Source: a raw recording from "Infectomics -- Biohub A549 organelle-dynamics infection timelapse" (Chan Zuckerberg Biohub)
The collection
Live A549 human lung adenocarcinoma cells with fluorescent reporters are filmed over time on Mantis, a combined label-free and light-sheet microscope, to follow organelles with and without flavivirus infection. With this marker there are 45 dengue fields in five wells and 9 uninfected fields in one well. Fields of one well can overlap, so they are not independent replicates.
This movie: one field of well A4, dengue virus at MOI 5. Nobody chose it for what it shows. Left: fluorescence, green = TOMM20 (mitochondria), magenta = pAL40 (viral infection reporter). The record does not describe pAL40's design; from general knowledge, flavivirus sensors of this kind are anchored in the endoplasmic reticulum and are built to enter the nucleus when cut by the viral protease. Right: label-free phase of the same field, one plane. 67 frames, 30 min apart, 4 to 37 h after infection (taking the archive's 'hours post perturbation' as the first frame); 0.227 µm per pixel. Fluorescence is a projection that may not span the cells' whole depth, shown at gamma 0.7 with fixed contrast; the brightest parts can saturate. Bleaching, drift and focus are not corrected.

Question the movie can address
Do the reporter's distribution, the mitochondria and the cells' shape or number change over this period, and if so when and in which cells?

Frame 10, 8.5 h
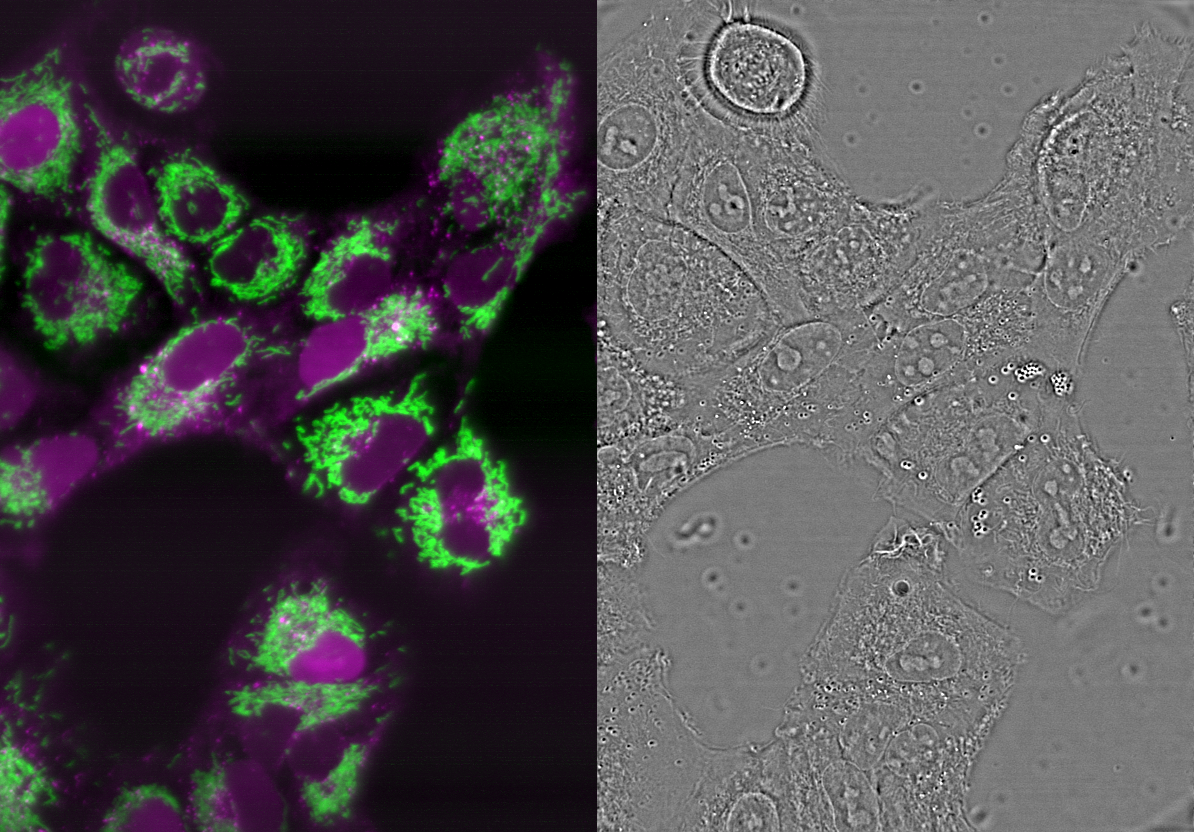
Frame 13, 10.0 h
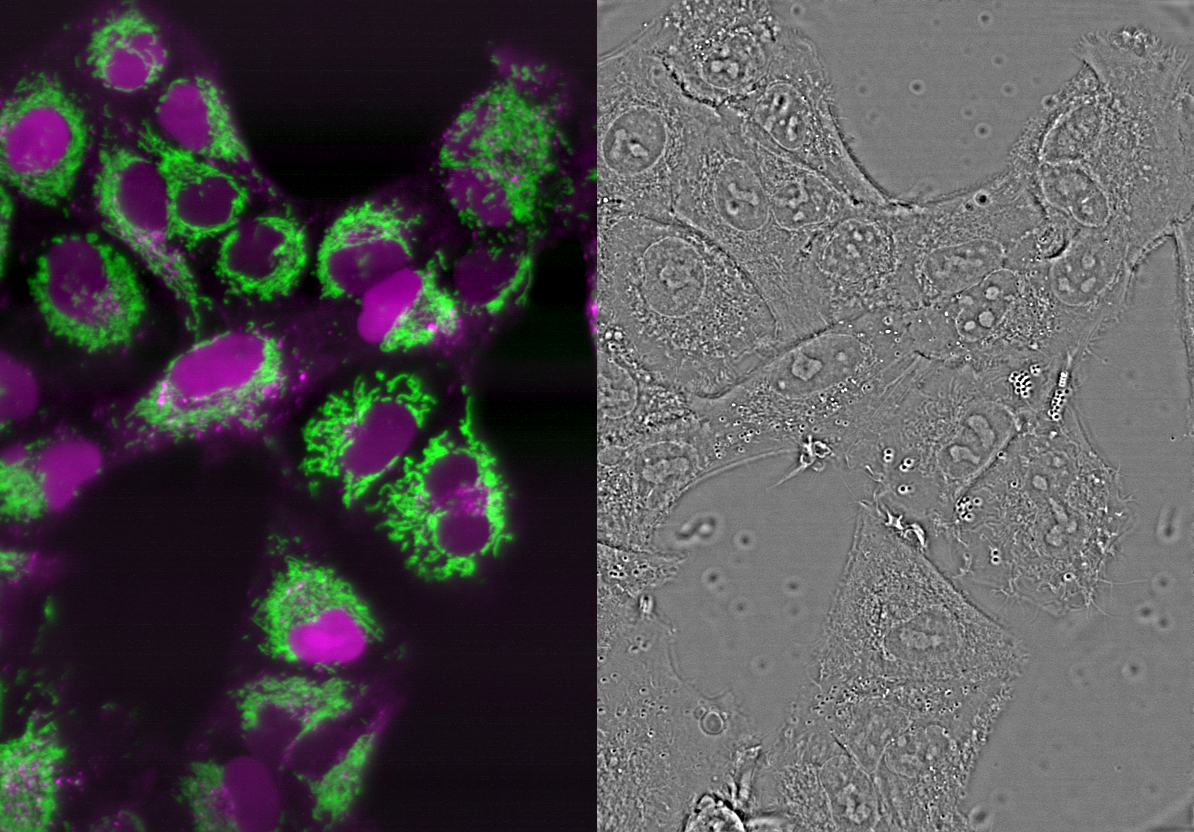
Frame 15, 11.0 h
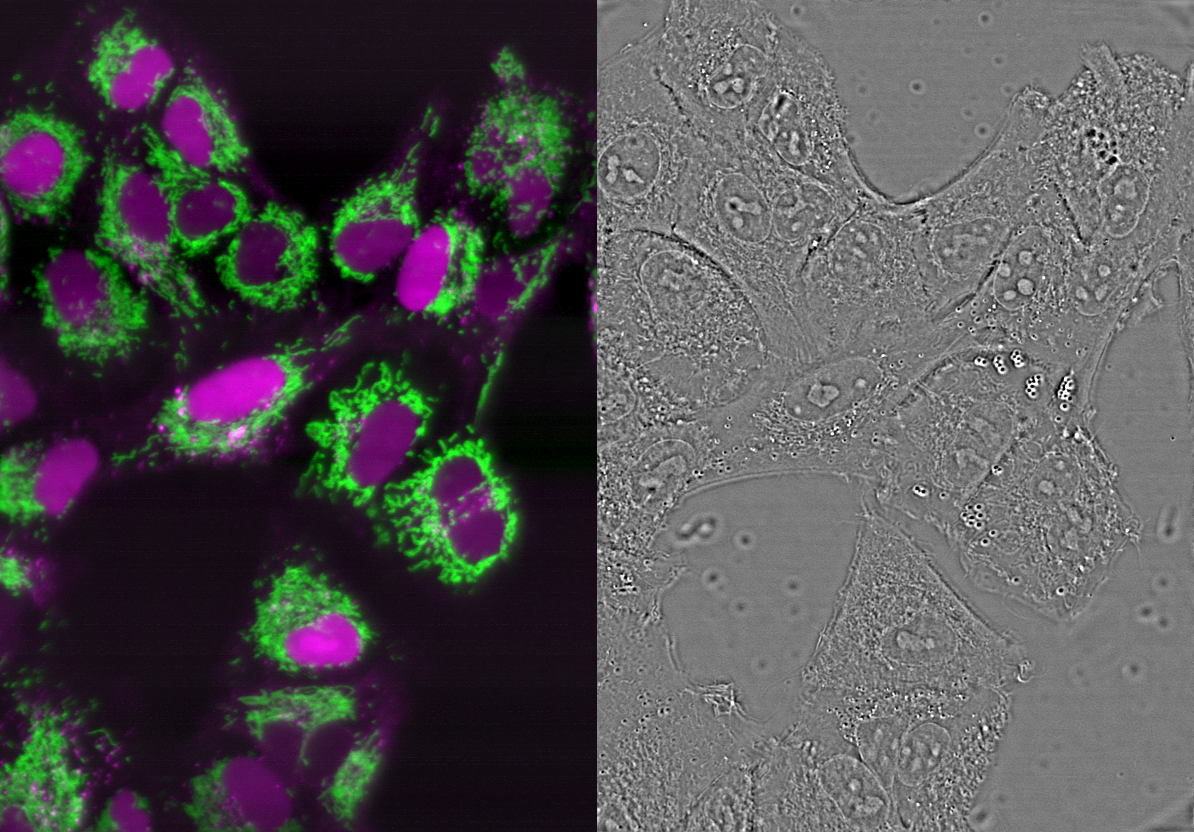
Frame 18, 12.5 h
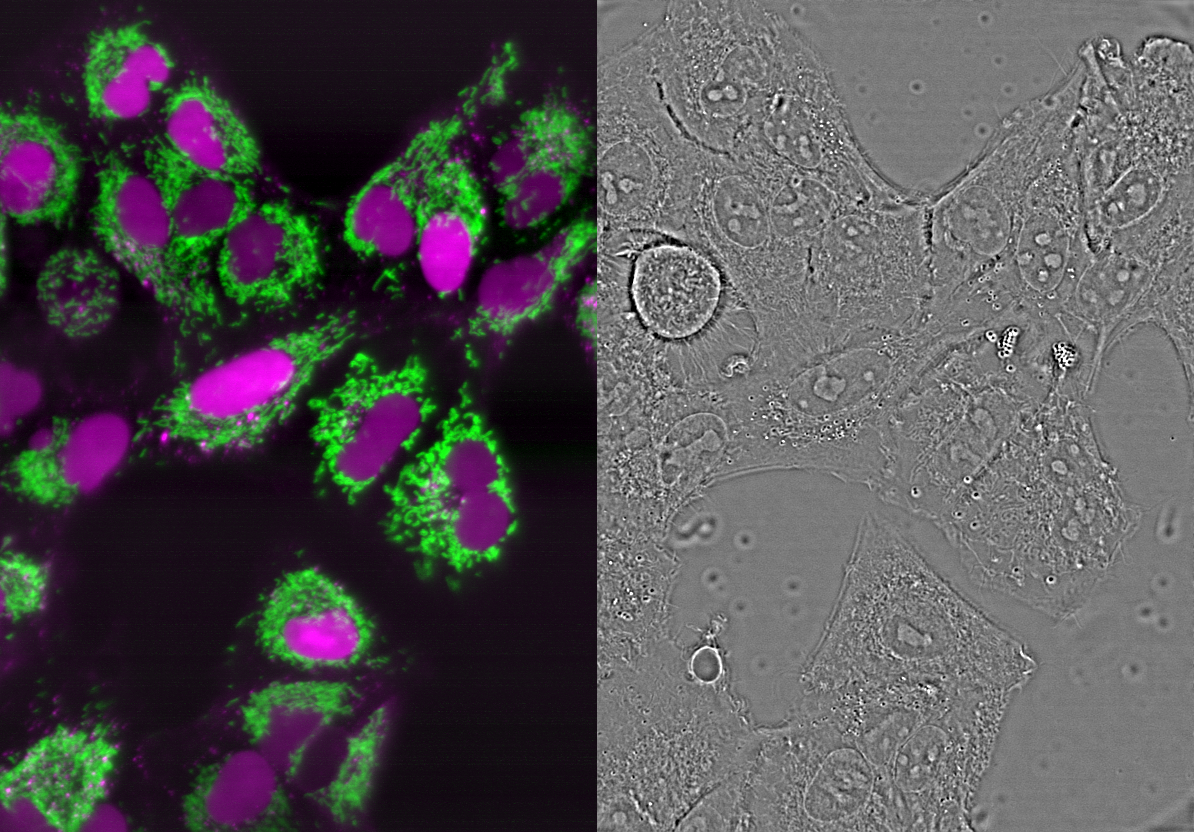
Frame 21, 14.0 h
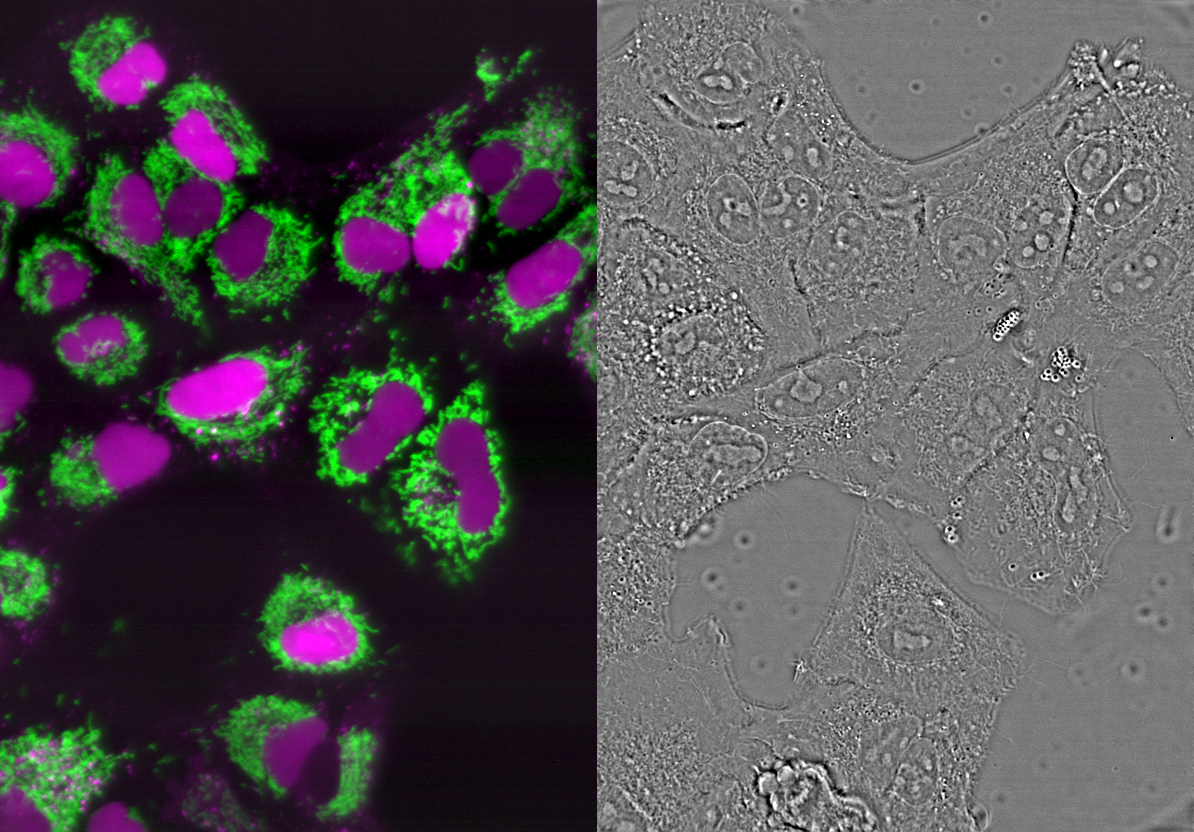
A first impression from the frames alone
A falling reporter signal may mark survivors, while a sustained one precedes death. Seen: the elongated central cell brightens among the first, dims from about 19 h and is alive at 37 h. The large lower-island cell also starts early, ends dimmer and lives. Several cells whose nuclei stay among the brightest until the preceding frames collapse (25.5, 27.0, 28.5, 33.5 h). Death therefore does not simply follow the earliest onset. Inference: survivors may clear the reporter or restrain viral translation and protease, while cells with sustained output die. Flattening, bleaching and turnover can also dim a nucleus, and the second-pair daughter that died at 35 h was only moderately bright.

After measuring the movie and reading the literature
Reporter dimming does not mark surviving dengue-infected cells
In one field two early-lit infected cells dimmed and lived while three bright ones died, but across five fields a steadier reporter signal came before death in only 6 to 10 of 25 to 29 deaths, and most bright cells elsewhere kept their signal and lived.

Two decisive tests cannot be run here: survivors were not stained for virus, and fate after 37 h is unknown. The test that can be run, slope before death against living neighbours, came out against the claim.

The reader's sightings are mostly right. The elongated central cell peaks near 13.5 h and falls to about a quarter by 37 h, alive; the large lower-island cell does the same. Five cells bleb and collapse between 25.5 and 35 h, four of them among the brightest nuclei. Up to 25 h, all five of the brightest nuclei with known fate fit the reader's rule: two survivors kept 0.55 and 0.68 of their 18.5 h value, three dying cells 0.84-0.91.

The rule does not hold beyond those cells. The dying cells were falling as well, for example 0.73 to 0.54. After about 26 h survivors dim together, to a median of 0.59 here and 0.67-0.70 in three other fields; cells already dead could not show that fall, so endpoints favour the claim by construction.

I compared each dying cell with cells of its field alive at the same frames. Over five fields the dying cell had the flatter nuclear signal in 10/29, 9/28, 6/25 and 6/25 deaths, depending on window and lead; correcting for area gave 10/29, 9/28, 6/25 and 8/25. Outside the main field, 19 of 25 bright survivors kept at least 0.84 of their signal over the window in which the two named cells dimmed; four bright cells that later died kept 0.63-0.84.

Some measurements lean the other way. The nuclear/ring ratio was flatter before death in 16/25 at one setting, 9/25 at another; brightness-matched, 3 of 5 main-field deaths were flatter; the hold-out field gave 4/7 at one setting. None is significant. The reverse rule, faster fall before death, appeared in four fields but not in the hold-out alone.

Dimming and deaths are seen; cause is untested. Bleaching probably contributes, and flaviviruses repress host translation (PMC5225315). The nearest paper opened, a Zika reporter in A549, already says nuclear signal can weaken through decreased expression or stability (PMC5850402). Only the negative result for dengue is left as new.

The projection may miss part of a nucleus, so flattening, focus or gamma and saturation could change one cell's apparent brightness; they could have helped make the main-field contrast and were not excluded for it. Five of 45 dengue fields were read, cells in a field are not independent, and a weak effect remains possible.

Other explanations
1) Dimmed cells restrain virus; sustained output kills. For: 5 of 5 brightest main-field nuclei to f43. Against: 10/29 or fewer deaths flatter than neighbours by nuclear median; 19 of 25 bright survivors elsewhere sustained. No antigen test. About 4%.

2) Brightness or peak marks death. For: peak percentile 0.69 (p 0.001) and level 0.62 (p 0.04) over 22 deaths; 4 of 5 main deaths at or above 0.92. Against: without main, landmark level AUC 0.49-0.63 and peak AUC 0.63-0.71, none significant; hold-out level percentile 0.35-0.41. About 25% for a weak effect.

3) The reverse: a faster fall precedes death. For: five fields, 6 h window, 0.36-0.37, p 0.02; landmark AUC 0.25. Against: chosen after looking, many windows, cells treated as independent, hold-out alone 0.44-0.57, nuclear/ring does not agree. About 10%.

4) Pure artefact of bleaching, illumination or projection. Could give part of the shared fall, not the spread in one field (0.39-1.32 from f45 to f66).

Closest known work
Nearest: PMC5850402 (opened, keyword passages): Zika protease-released nuclear GFP in live A549, followed to death. Same: nuclear translocation, single-cell death timing, and the statement that nuclear signal may weaken 'because of decreased expression or stability'; over half die within 16 h. Differs: Zika; slope is not related to fate in the passages read. What is left as new here is only a negative result for dengue: the decline does not sort survivors from dying cells.

PMC9640912 (opened, passages): ER-anchored reporter, dengue in U2OS, nuclear signal from about 8 h, 20 h of imaging. Same kind of reporter (pAL40's design is not in the record); no fate analysis in the passages read.

PMC5225315 (opened, passages): dengue and Zika repress host translation; a candidate cause of dimming.

PMC10653888 (not opened; abstract): translation arrest differs between viruses.

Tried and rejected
- First automatic death-to-track assignment had errors; corrected by eye.
- Mitoses, vacuolating cells and border cells excluded by eye from death candidates. The death list may be incomplete.
- Area-corrected total, nuclear/ring ratio and area slope, windows of 4 and 6 h, leads of 1 and 2 h, five fields; also an 8 h window in four fields: no setting significantly supports 'sustained precedes death'.
- Matching on brightness and onset; landmarks at f37, f41, f45; main excluded.
- Retention landmark at f37 showed no relation (AUC 0.46).
- Reverse effect in the held-out field: not reproduced.
- Onset against later slope in survivors: rho 0.15, p 0.16.

